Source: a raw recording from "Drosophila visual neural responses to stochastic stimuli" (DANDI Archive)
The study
The authors alter ion channel expression in single cell types of the fly motion-detection circuit, and image direction-selective T4 (light edges) and T5 (dark edges) neurons to ask how input timing sets speed tuning. T4 receives excitation from Mi1 and Tm3 and inhibition from Mi4 and CT1.

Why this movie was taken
It is one of many recordings, not selected for content and possibly uneventful. By its label (T4T5_GC6f_Mi1) it is a genetic control: Mi1 driver, no manipulation. A living female fly's optic lobe is imaged by two-photon (930 nm); T4 and T5 express GCaMP6f, brighter when calcium rises. Left: fluorescence, fixed contrast. Right: dF/F against each pixel's 25th percentile, -100% (black) to +654.8% (white). Clip 0 to 59.69 s, 195 frames, each averaging 4 raw frames (first 780 of 11199; 13 Hz assumed, the series header says 3 Hz); 1 px smoothing. The session used visual stimuli, but those shown here and their times are not stored. Stored frames appear motion-corrected; 163 raw frames shifted over 8 px were moved back, so black margins and jumps may occur and change values there need caution. Stripes or uniform flicker are probably stray stimulus light. Scale and orientation are unknown.

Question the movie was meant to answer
Does T4/T5 fluorescence change in this control fly during the clip, and if so where and when, as distinct from image shifts or stray light?

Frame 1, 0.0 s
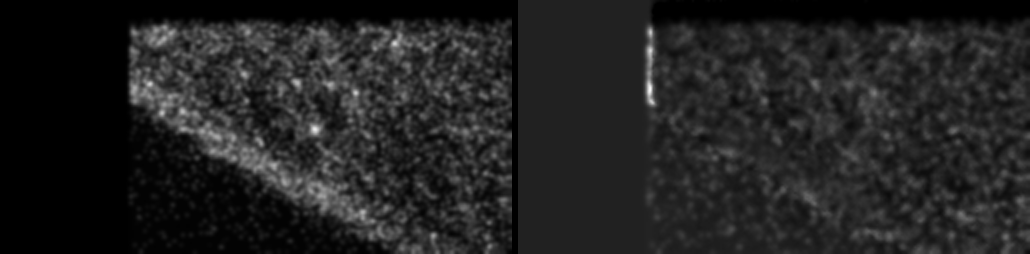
T4 and T5 neurons, the fly's first direction-selective cells, fill this piece of optic lobe with GCaMP6f, so brightness follows both how much labelled membrane is packed in a place and how much calcium it holds. From other work, T4 dendrites in the medulla compare fast excitation from Mi1 and Tm3 with inhibition from Mi4 and CT1, offset in space and time, to respond to light edges; T5 dendrites in the lobula do the equivalent for dark edges. Both send axons to the lobula plate, where four layers each carry one preferred direction. The study changes input-cell channels to shift this timing; this Mi1-driver control should show the unaltered circuit.

At the start the cells appear near baseline. A denser band borders the dark, unlabelled region, probably a neuropil layer rich in T4/T5 processes, though I cannot say which; the rest is dimmer and grainy with a few bright points, perhaps terminals or neurites. The dF/F map shows only low, scattered values, with no layer or cluster standing out, so no coordinated calcium response is evident. The intense line at the tissue's cut-off side is a shifted image margin, not activity. Whether a stimulus is on is unknown.

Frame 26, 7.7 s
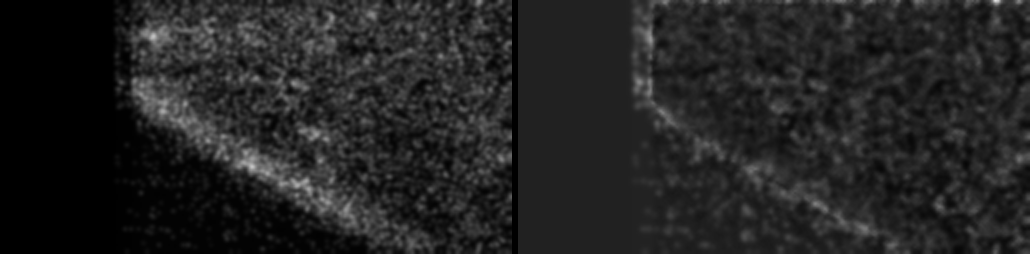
T4 and T5 start with a brief, shallow rise and then stay quiet. Across the labelled tissue fluorescence is about 20% higher at 0.3 s than afterwards, with the largest excess in the dense band, and settles within about 1.5 s. The unlabelled region does not brighten with it, so stray light is unlikely; a visual onset at the start of the recording could drive it, but the cause is not recorded. From then to 7.7 s there is no coordinated calcium rise.

The dF/F rise along the band at 3.7, 5.2 and 7.7 s is a thin line on its outer border only, and it is absent at 2.5 and 6.5 s. The band keeps its width and brightness while its border sits slightly farther out, so the line marks labelled tissue sliding over normally dark ground. The doubled margin at 7.7 s supports this.

A small spot in the dim neuropil recurs in the same place, so it is a real structure, perhaps a neurite or terminal. A second, nearby spot is faintly raised at 3.7 s and visible again at 6.5 s; local calcium or focus could explain it. Quiet cells are expected if nothing moves on the screen.

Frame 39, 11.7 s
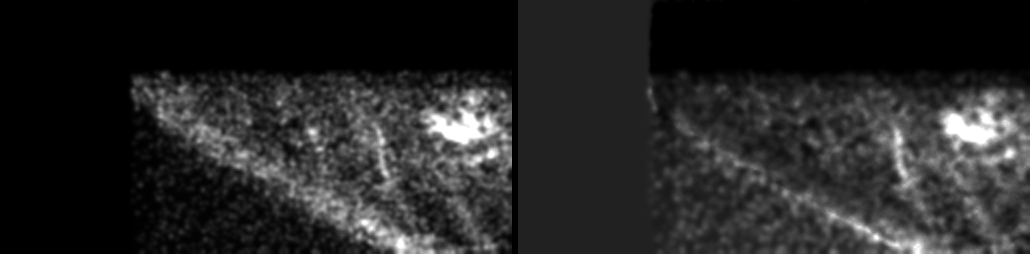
T4 and T5 processes probably begin to answer a moving visual stimulus. The unlabelled region, where GCaMP6f is absent, brightens steadily from about 8.6 s and has nearly doubled by 11.7 s; this is most likely stimulus light spreading over the screen. Shortly after it starts, several patches in the neuropil away from the band light up at 9.2 to 10.2 s, one of them more than twofold, then fade by 10.5 to 11.1 s. Local patches that rise and decay while the dense band and the small persistent spot hold their places are best explained by calcium.

The active zone then changes: a forked strand appears at the field edge near the band's far end from 11.1 s, and by 11.7 s a saturated cluster and a thin process, probably a neurite, stand out. Successive places lighting in turn would be expected of retinotopic cells reached one after another by a moving light edge.

The band's outer border lights in dF/F as a line, so small displacements continue, and a wide empty margin opens at 11.7 s. That margin could add errors, but the tissue still visible is the same tissue.

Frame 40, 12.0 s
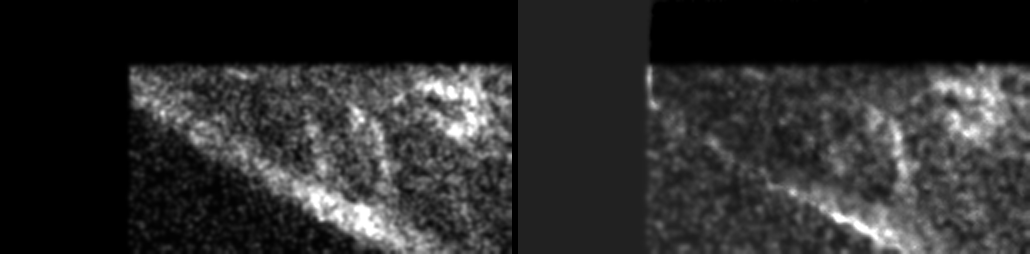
The dense band now joins the response: its far end brightens about 2.5-fold in roughly 0.3 s, across its whole width. Calcium entering processes already in the band would do this. The band keeps its usual width and only a small outward shift, seen as the brightest dF/F on its outer edge, accompanies the rise; displacement alone could not more than double the brightness of the band's core.

The band is probably layer 10 of the medulla, where T4 dendrites lie (PMC6797552): it borders a large unlabelled neuropil, as M10 borders the rest of the medulla, and it responds while stimulus light is increasing. Thin processes run from the deeper neuropil toward its bright stretch, as expected of T4 neurites crossing the optic chiasm in bundles.

In the deeper neuropil the saturated patch gives way to a beaded, partly closed loop whose upper arc lies where tissue was dimmer before. Different terminals becoming active in turn can produce such a change of outline, with no need for one structure to change shape. A small change of focus may contribute.

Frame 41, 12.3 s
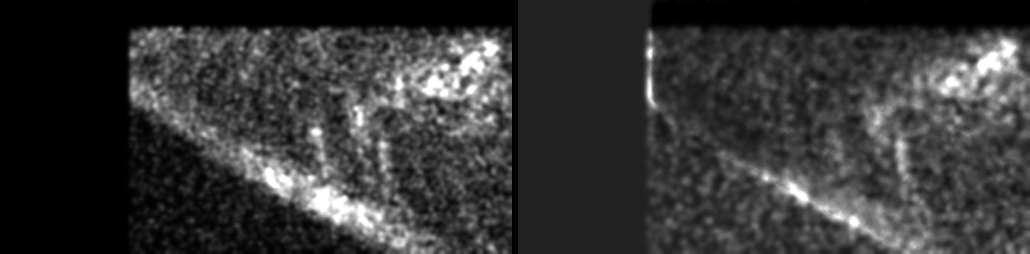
Activity is spreading along the presumed T4 dendrite layer. In about 0.3 s the dense band's bright stretch extends from its far end into its middle, at roughly twice the resting level or more, while the band keeps its width. A travelling rise within a layer that stays put fits neighbouring T4 columns being reached one after another by a moving light edge. Stimulus light is still increasing, as the unlabelled region shows.

The deeper neuropil shifts its activity too: the loop becomes a slanted, clumped cluster, partly over tissue that was dimmer before. Separate terminals switching on while others decay would regroup the pattern this way. The small dark gaps may be unlabelled profiles, though noise could make some of them.

The empty margin shrinks, yet the band response grows, so the two do not rise and fall together. The thin process now appears in separate pieces and the small persistent spot still has a faint strand toward the band, probably neurites in chiasm bundles. The dF/F peak on the outer border shows that some sideways displacement remains and inflates values there.

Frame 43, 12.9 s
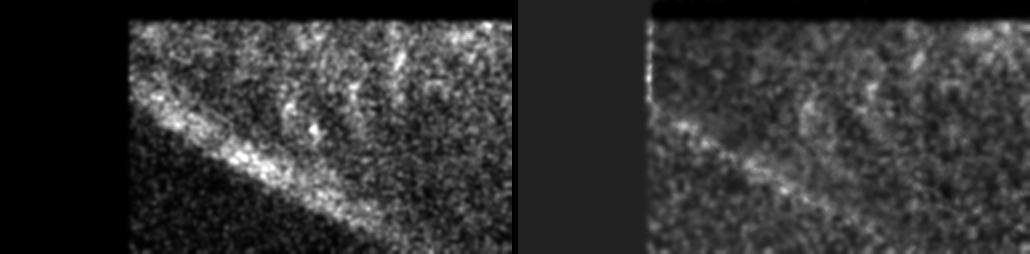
The wave of activity travels on through the T4 dendrite layer. The band's far end, bright at 12.0 s, has dropped back close to rest by 12.9 s, while its middle and then its near end reach about twice their resting brightness at 12.6 to 12.9 s. The band keeps its width and nearly its position throughout, so this is a calcium response moving along a fixed layer, crossing the visible band in less than a second. In another control fly, recorded with almost no displacement, the matching band brightens about threefold at the same time, which makes a visual stimulus shared by the two sessions the likely driver.

The deeper cluster fades over the same frames, and the activity passes to a curved strand and fragments nearer the field edge opposite the band. GCaMP6f can fall this fast as calcium clears, and different processes taking over explains the change of outline.

The small persistent spot stays in nearly the same place. The weaker dF/F line on the outer border marks the end of a small displacement that accompanied the response without causing it.

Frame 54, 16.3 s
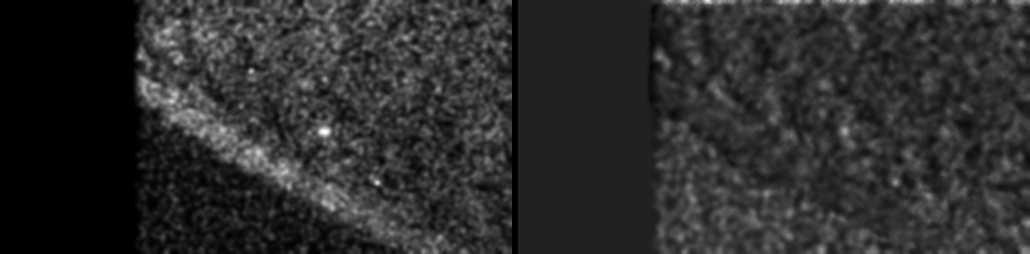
T4 and T5 calcium falls back once the stimulus has swept past. The dense band drops from about twice its resting level to near rest over roughly 1 to 2 s, as GCaMP6f fluorescence would after a brief response. The neuropil far from the band, which had responded at 9.2 to 10.2 s, lights again in one patch at about 13.2 s and then fades, so the wave seems to finish there.

Stimulus light reaches a plateau at about 14.5 to 15.4 s: the unlabelled region is now nearly three times as bright as at the start. The same small amount is added to the labelled tissue, and once it is allowed for, the band and neuropil are at their earlier level. The cells therefore respond to the change as it passes and not to the steady light that follows, as expected of motion detectors.

Small displacements continue: at 15.1 s dF/F lights the band's outer border as a thin line while the band stays dim. The small persistent spot flickers between faint and bright in place; focus, noise or local calcium could do this.

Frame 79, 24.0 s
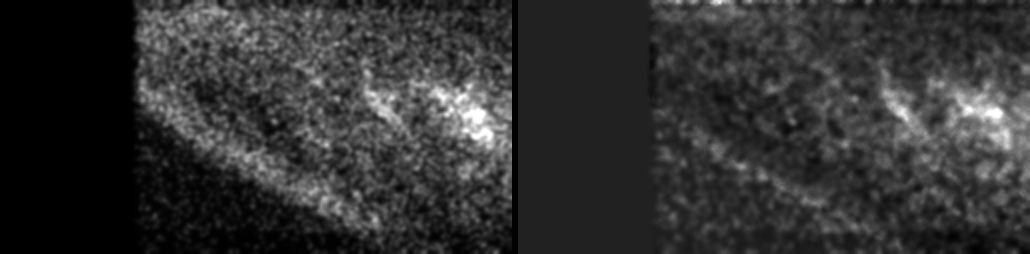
T4/T5 processes in the deeper neuropil respond again, this time as the screen probably darkens. The unlabelled region stays bright until about 21 s and then loses light steadily. With the light steady there is no coordinated calcium rise; the small persistent spot only flickers.

From 22.8 s a patch brightens at the field edge near the band's far end. By 23.4 s strands light beside the persistent spot, by 23.7 s several oblique strands and a cluster stand out, and by 24.0 s the activity has moved on to one strand and a clumped cluster. The cut edge of the tissue hardly shifts during these frames, so displacement explains little of it. Several of these places also lit at 11.4 to 11.7 s, and a structure that brightens repeatedly in one place is more likely active than newly carried into view.

The dense band does not brighten. T4 is known to respond to light edges and T5 to dark edges (PMC5582866), so this fits a dark edge driving T5 while the T4 dendrite layer stays silent. A thin dF/F line on the band's outer border is a small displacement.

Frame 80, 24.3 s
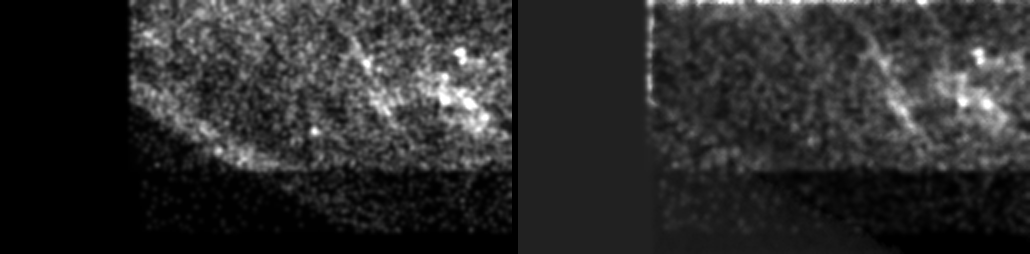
The presumed T5 response moves to further processes. In about 0.3 s the oblique strand becomes thinner and can be followed farther in dF/F, the cluster resolves into separate bright points, and another compact point appears beside it. Neighbouring neurites and terminals being switched on in turn by an advancing dark edge would change the pattern in this way; the unlabelled region shows that stimulus light is still falling. A small change of focus may add to it.

The part of the dense band still in view stays at its resting level. The same layer had brightened more than twofold at 12 to 13 s as light increased, so it favours light increments, which supports T4 dendrites in medulla layer 10. T5 dendrites lie elsewhere, in the lobula.

The band seems to end abruptly, with dF/F below baseline beyond that edge; this is empty margin averaged into the image after a large shift, not falling calcium, and nothing can be said about the hidden part. The persistent spot is back in its usual place, so the tissue in view is the same. Whether the shift is a real movement or a slip of the stored alignment cannot be told.

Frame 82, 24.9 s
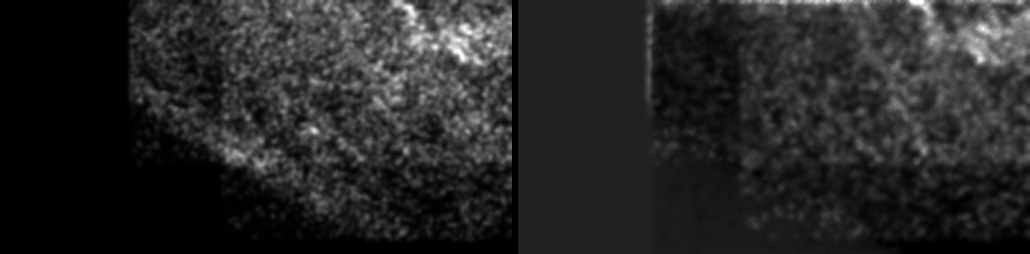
Activity in the deeper neuropil travels on toward the field edge opposite the band over about 0.6 s. By 24.6 s the oblique strand has broken into faint patches, and the clumped cluster is replaced by a compact bright patch nearer that edge, with a short strand running to it. By 24.9 s the patch is more diffuse and only traces of the first strand remain. Earlier processes fading while later ones light is what a moving dark edge would produce in retinotopically arranged T5 cells; the fading is as fast as GCaMP6f allows.

This order, from the band's far end toward the opposite field edge, is the same as in the deeper neuropil at 11 to 13 s, so the dark edge may be moving the same way as the earlier light edge.

The compact spot in the dim neuropil keeps its place, so the section has not slid. The dense band can again be followed past its abrupt end at 24.3 s and shows no rise. The newly darkened stretch of band and neuropil at 24.9 s has a straight border, so it is averaged margin, not lost calcium.

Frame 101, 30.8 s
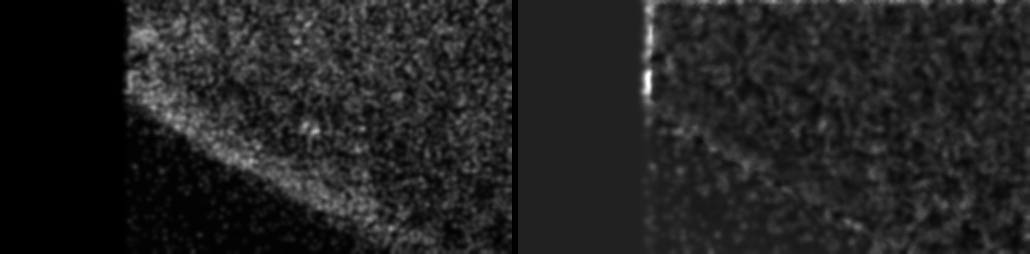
T4 and T5 calcium decays after the sweep and the cells then stay quiet to 30.8 s. Stimulus light has reached its low level by about 25.8 s. The bright patch is reduced to traces by then, while a diffuse excess in the neuropil farthest from the band takes until about 26.8 s to fade. Because the stray light is already flat, this slower tail is probably GCaMP6f clearing calcium after the response, though the brain easing into place could look similar. The dense band is visible along its length again at its resting level.

The lack of a response in steady dark, as in the steady light before it, again shows cells driven by change.

The small persistent spot stays visible throughout, slightly elongated at 26.8 s and split in two at 30.8 s. This fits a thin neurite or pair of terminals, though noise could cause the split. An isolated bright point at 29.8 s is absent before and after, so it is probably detector noise, not a neuron firing.

At 30.8 s the band's outer border again lights in dF/F without the band brightening, indicating another small displacement.

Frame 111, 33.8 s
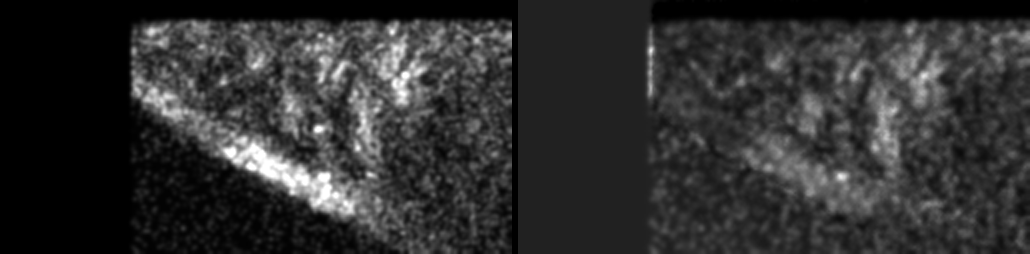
The presumed T4 dendrite layer responds strongly again as the screen brightens. The unlabelled region begins to rise at about 32 s. Faint patches appear in the neuropil at 32.9 s and strengthen by 33.2 s; the middle of the dense band has roughly doubled by 33.5 s, and by 33.8 s a long stretch of it reaches 2.5 to 3 times its resting brightness.

The dF/F rise fills the band's width, with no line along its outer border, and the band's border and width stay where they were. The small persistent spot also holds its place. Calcium entering T4 dendrites already in view explains this, and sliding tissue does not. The band has now responded to both increases of light and not to the decrease between them. In another control fly without large displacements the matching band brightens about threefold at the same moment.

Several strands that lead toward the active stretch light with it and are probably bundles of T4 neurites in the chiasm, where both cell-body fibres and axons run (PMC6797552). An empty margin opens from 33.2 s but is still narrow.

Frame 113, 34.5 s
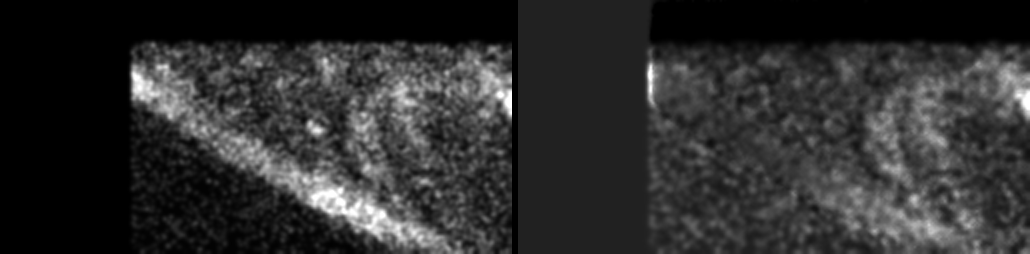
The calcium response travels along the T4 dendrite layer, now in the opposite direction to the first time. Over about 0.7 s the dense band's peak moves from its middle toward its far end, which reaches about three times rest at 34.5 s while the middle is already falling; a short stretch at the near end also lights at 34.2 s. At 12.0 to 12.9 s the far end had led. The band's width and border do not change, so this is activity moving through a fixed layer.

From other work, T4 and T5 are arranged retinotopically, so a light edge moving one way and later the other would give just such a reversal. The deeper neuropil agrees: its pattern at 34.5 s, a curved streak with a bright patch at the field's far side, resembles that of 12.3 s, and 34.2 s resembles 12.6 s.

The empty margin widens during the sweep, but the small persistent spot keeps its place. The stored alignment may be slipping because of the bright response, or the fly may be moving; either would add error without creating the sequence.

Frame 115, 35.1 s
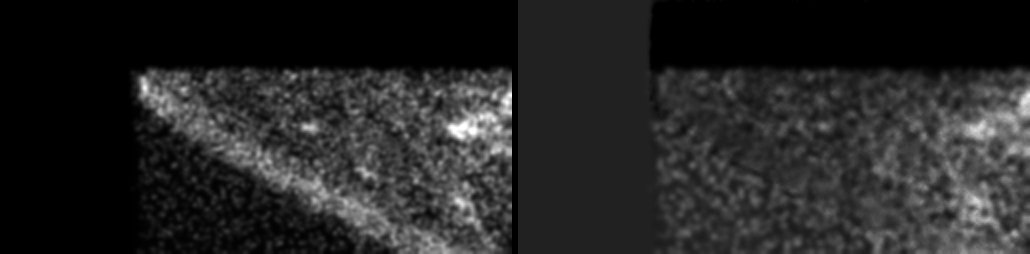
The sweep leaves the dense band and continues in the deeper neuropil. Over 0.6 s the band loses its excess and returns nearly to rest, as GCaMP6f can after brief activity, and the curved streak splits into fragments by 34.8 s and then fades.

At the far side the saturated patch separates into bright points, and by 35.1 s a compact clump stands farther into the neuropil. Its place is the one that lit at 11.7 s, and the pattern at 34.8 s matches that of 12.0 s. The earlier sequence is therefore being run through backward: the clump led then and follows now. The same structures reappearing in reverse order are best explained by a light edge crossing the visual field in the opposite direction. A drifting section would have to retrace its path exactly.

A separate strand near the band's far end also brightens, and is probably a bundle of neurites. The small persistent spot dims and recovers in nearly the same place. The empty margin is wide, so structures near the cut edge cannot be followed, but the tissue still in view has not changed its layout.

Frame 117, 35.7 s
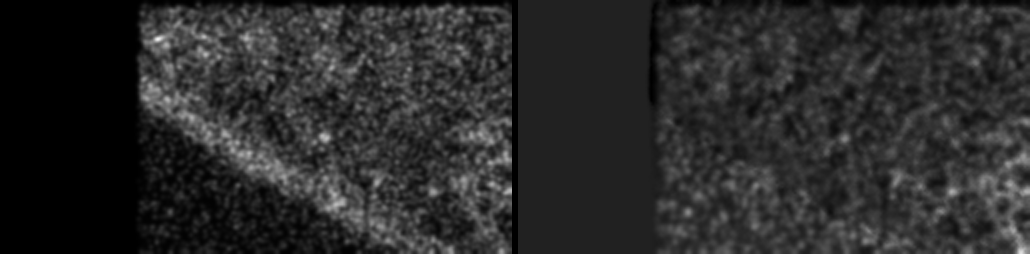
The last cells reached by the sweep respond and then fade. At 35.4 s the clump has broken into bright points and a strand near the band's far end sharpens into a long, thin line, probably a neurite bundle now filled with calcium. This pattern closely matches 11.4 s, which came at the beginning of the first sweep, so the order is again reversed. By 35.7 s both have dimmed to a mottled excess, which fits calcium clearing. The unlabelled region shows stimulus light still rising toward its plateau.

The dense band is back near rest, so dendrites and the deeper strands were active in turn, not together.

The empty margin is only partly filled at 35.4 s, because the averaged raw frames straddle its closure, and it is almost gone by 35.7 s. The small persistent spot moves only slightly meanwhile. A margin that opens and closes while the layout of the tissue is kept points to a passing sideways shift or a slip of the stored alignment, not to a change of depth. The half-filled frame makes brightness near the cut edge unreliable.

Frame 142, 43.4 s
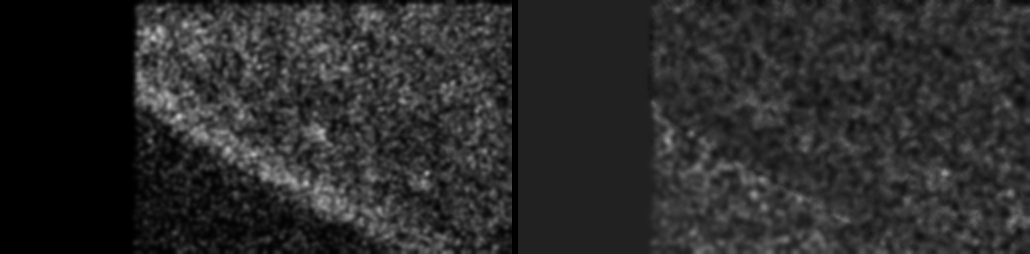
T4 and T5 finish responding and are quiet for the rest of this interval. A patch at the field edge opposite the dense band rises from about 36 s, peaks at 37.2 s at roughly two and a half times rest and fades within about 1.5 to 2 s, keeping its position. The same place had lit at 9.2 to 10.2 s, at the start of the first sweep, and again near its end at 13.2 s. A fixed place that rises and decays at the pace of GCaMP6f is most simply a calcium response, and its late turn here fits the reversed sweep. A short strand beside it is gone by 38.2 s.

The unlabelled region reaches its plateau at about 37 s, and the same small excess is spread over the labelled tissue. With this allowed for, band and neuropil are at rest: steady light again evokes no lasting response.

The band's outer border lights in dF/F at 36.9 s and partly at 43.4 s while the band stays steady, so small movements continue. The small persistent spot flickers with no trend; focus, noise or local calcium could explain it.

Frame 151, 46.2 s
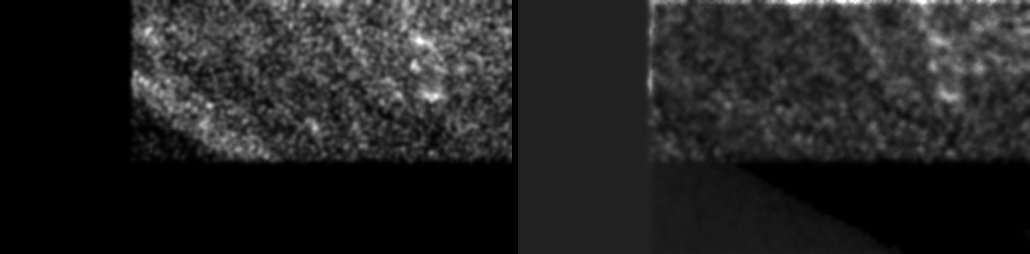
T4/T5 processes in the deeper neuropil begin a second response to darkening. The unlabelled region stays bright until about 45 s and then loses light. At 45.5 s a thin, straight strand, probably a neurite, brightens at the field edge opposite the band, while the tissue's cut edges have hardly shifted; by 46.2 s a row of bright clumps stands beside a fainter strand. The pattern at 46.2 s resembles that of 24.6 to 24.9 s, late in the first darkening, so the same structures are active again, which a chance displacement would not readily achieve.

The dense band does not brighten up to 45.8 s, as expected if it holds T4 dendrites and the stimulus is a dark edge driving T5. At 46.2 s a wide empty margin cuts off much of it; black dF/F there is margin, not falling calcium.

Before this the cells were quiet. The small persistent spot flickers in place, and a second compact spot nearer the band appears at 44.3 s and again at 45.5 s, so it is probably another neurite or terminal. The persistent spot keeps its place at 46.2 s, so the tissue still in view is the same.

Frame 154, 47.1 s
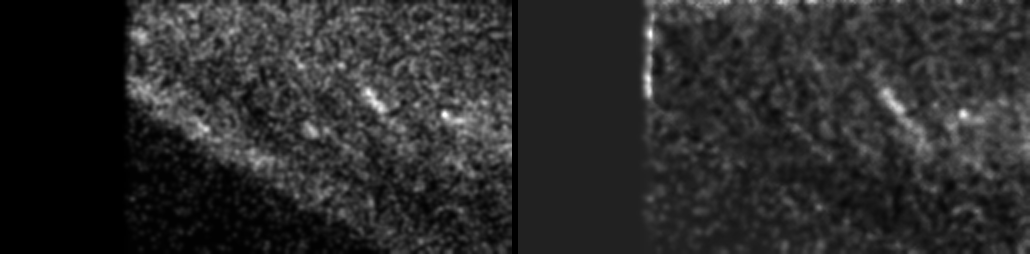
The presumed T5 response moves through the deeper neuropil in the reverse of its earlier order. The pattern at 46.8 s matches 24.3 s and that at 47.1 s matches 24.0 s, so processes that lit early in the first darkening now light late. A dark edge crossing the visual field the opposite way would do this.

The oblique strand, probably a neurite bundle, rises from faint at 46.2 s to a long bright streak at 46.8 s and a more compact segment at 47.1 s, staying in the same place relative to the small persistent spot from 46.5 s. That is the behaviour of a fixed process filling with calcium. The neighbouring clumps regroup into one spot, then two, then one with a tail, as neighbouring terminals become active in turn.

The empty margin stays wide through 46.8 s and then closes within one averaged frame, uncovering the dense band at about its usual brightness. Just before and just after the gap the band is at rest, so the T4 dendrite layer shows no sign of having responded. The persistent spot flares at 46.8 s and fades at once, matching its earlier flicker.

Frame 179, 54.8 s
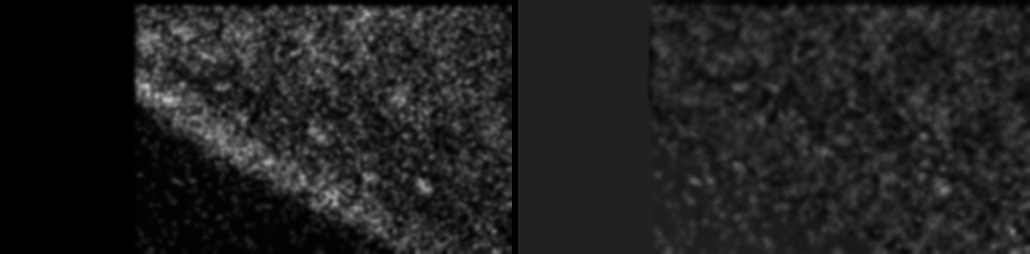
The presumed T5 response ends and T4 and T5 are quiet for the rest of this interval. At 47.4 s two parallel strands are lit and at 47.7 s activity lies beside the small persistent spot and near the band's far end, so the sweep is still moving; by 48.3 s it is almost gone. The order is again the reverse of 23.1 to 23.7 s. The excess in the deeper neuropil decays over about a second, as GCaMP6f does. Stimulus light reaches its low level at about 49.5 s and the cells stay silent in the dark that follows.

A third compact spot now stands out, farther along the band than the second one seen at 44.3 and 45.5 s. It recurs at 49.5 s and from 52.3 to 54.8 s, so it is probably a real neurite or terminal. It is brighter than earlier in the recording while the persistent spot is a little dimmer, and the band's border has drifted slightly toward the neuropil; a slow change of section explains this better than activity. At 49.5 s part of its dF/F rise is displacement. The dense band stays steady.

